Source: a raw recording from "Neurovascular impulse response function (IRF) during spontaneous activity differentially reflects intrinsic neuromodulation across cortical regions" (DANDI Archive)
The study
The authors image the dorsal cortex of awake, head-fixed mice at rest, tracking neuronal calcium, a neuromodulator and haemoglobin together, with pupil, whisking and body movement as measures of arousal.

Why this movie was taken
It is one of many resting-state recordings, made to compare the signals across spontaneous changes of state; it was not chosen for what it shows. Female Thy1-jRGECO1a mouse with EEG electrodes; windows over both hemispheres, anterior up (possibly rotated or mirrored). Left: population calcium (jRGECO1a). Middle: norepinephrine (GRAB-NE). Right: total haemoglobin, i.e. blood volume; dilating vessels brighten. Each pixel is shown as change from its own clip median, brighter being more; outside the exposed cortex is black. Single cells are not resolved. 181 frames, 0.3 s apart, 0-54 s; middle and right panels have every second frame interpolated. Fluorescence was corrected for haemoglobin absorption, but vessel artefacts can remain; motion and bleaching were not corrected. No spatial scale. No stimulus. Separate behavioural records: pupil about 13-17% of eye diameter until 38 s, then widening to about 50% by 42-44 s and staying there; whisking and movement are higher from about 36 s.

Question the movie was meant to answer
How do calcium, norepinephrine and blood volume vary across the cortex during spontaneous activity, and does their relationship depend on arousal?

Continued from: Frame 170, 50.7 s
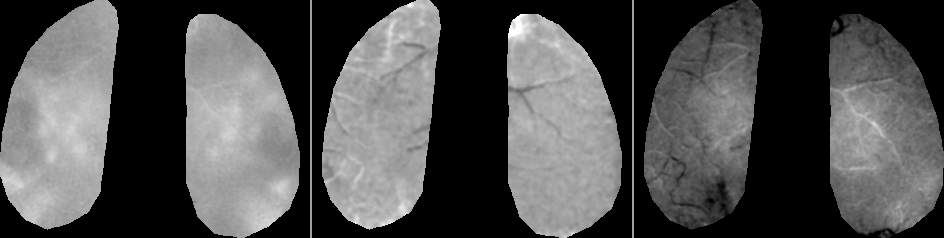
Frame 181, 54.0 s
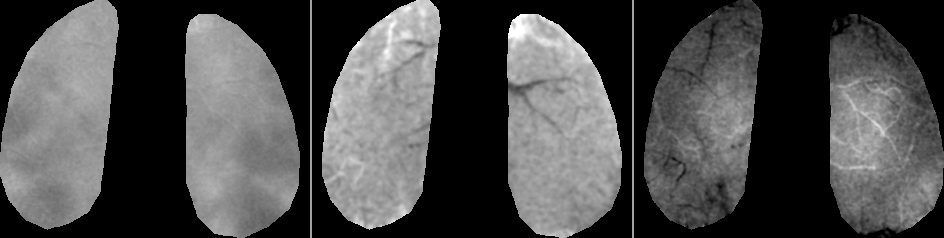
The aroused cortex fires its most intense and widespread activity so far, and its vessels answer quickly. Small mirrored pyramidal foci stand out at 51.3 s over rising background activity, then broad medial and posterolateral populations fire on both sides at 51.9 s while lateral cortex stays lower. Cortex-wide calcium then averages about 8%, roughly twice that of the 36.3 s burst; the shared medial focus again makes limb and trunk sensorimotor drive likely. Firing wanes from 52.2 s, rebounds at 53.1 s mainly in one hemisphere, and by 54.0 s is even but still above its low-arousal level.

Blood volume stays modest until 52.2 s, then the looping arterial network fills by 52.8 s, nearly twice as much in one hemisphere despite similar firing. That hemisphere also showed the larger response after 36.3 s and larger swings at rest, so the asymmetry is probably a lasting vascular or optical difference. Blood is receding by 54.0 s, sooner than after the 36.3 s burst; norepinephrine may shorten dilation, but the intense firing was also briefer here.

GRAB-NE rises between vessels, mostly anteriorly, by 52.2 s, then declines as arteries fill. Real release is possible, but a vessel flipping from dark to bright and back implicates haemoglobin or movement. Blood still follows strong firing during arousal; one transition cannot isolate norepinephrine's effect.

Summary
Pyramidal cells set regional calcium, their firing dilates arterioles, and locus coeruleus axons supply norepinephrine that tracks arousal and can constrict vessels. From 0 to about 36 s, with a small pupil, the cortex cycled through mostly mirrored regional up and down states lasting a few tenths of a second, probably paired by callosal or shared thalamic drive. Most populations fell quiet at 26.1 s, rebounded by 26.4 s, and fell quiet again at 27.0 s. Blood volume swung every 3-5 s in both hemispheres, reached its lowest level at 11.4-12.0 s, and followed regional calcium only weakly, best after about 0.6-1.2 s; brief lateral bursts (6.6, 10.5, 28.5 s) gave no clear rise. From 36.0 s, as movement rose, medial, probably sensorimotor, populations fired intensely; arteries filled by 37.5 s and blood peaked near 38.4 s. As the pupil widened, broad firing returned at 40.5-42 s and GRAB-NE rose from about 40 to 43 s and stayed high, while blood fell back to slightly below its median by 47 s. Firing at 48.0 s and its peak at 51.9 s brought renewed filling by 50.1 and 52.8 s.

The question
The movie answers this partly. Calcium varies as fast, regional, largely mirrored patterns (0.0-35.7 s); blood volume is slower and follows strong, sustained firing, clearest in medial cortex from 36.3 to 39.3 s. Norepinephrine shows no convincing sustained change before 36 s; a brief GRAB-NE rise at 10.2 s, just before blood dropped and with slight movement in the record, could be a small pulse. The broad, lasting rise of about 3% from 40-43 s is the best evidence of arousal-related release. It exceeds the fluctuations of about 1-2% in a separate mutant-sensor control, and a rise with pupil widening recurs in another run of this mouse. The relationship probably changes: at 44.7-47.1 s calcium averages about 3% above its low-arousal level, yet blood is no higher, as added constriction would predict, although recovery from hyperaemia could contribute. Firing still recruits blood during arousal (50.1, 52.8 s). GRAB-NE vessel lines and rings (11.7, 38.4, 46.5 s) indicate haemoglobin or movement artefact, and one transition cannot separate norepinephrine from movement.

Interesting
First, the medial burst at 36.0-36.3 s preceded the main pupil widening, after 38 s. Cortical or motor activity may lead this arousal shift, though the pupil is slow and its record is averaged over 2 s. Another run of this mouse shows a similar order, but a shorter medial burst at 27.3 s came with neither movement nor pupil change, so the burst alone is not enough. Aligning many transitions to movement onset, then silencing locus coeruleus, would test it.

Second, long branches from the lateral edge filled around 37.5 s over cortex that stayed quiet, while a vessel running to the midline, probably a draining vein, filled only later. Dilation may spread upstream along arterial walls by endothelial conduction. I am moderately confident of the spread and less sure of the mechanism; two-photon diameter imaging, with focal disruption of endothelium or its gap junctions, would test it.

Third, similar bilateral firing at 51.9 s filled one hemisphere nearly twice as much (52.8 s). The same side responded about 1.6 times more after 36.3 s and swung more at rest, so a lasting difference in vascular reserve, window quality or focus is likelier than a momentary difference in norepinephrine. Repeated sessions, matched sensory stimulation of each side and a carbon dioxide challenge would separate these.

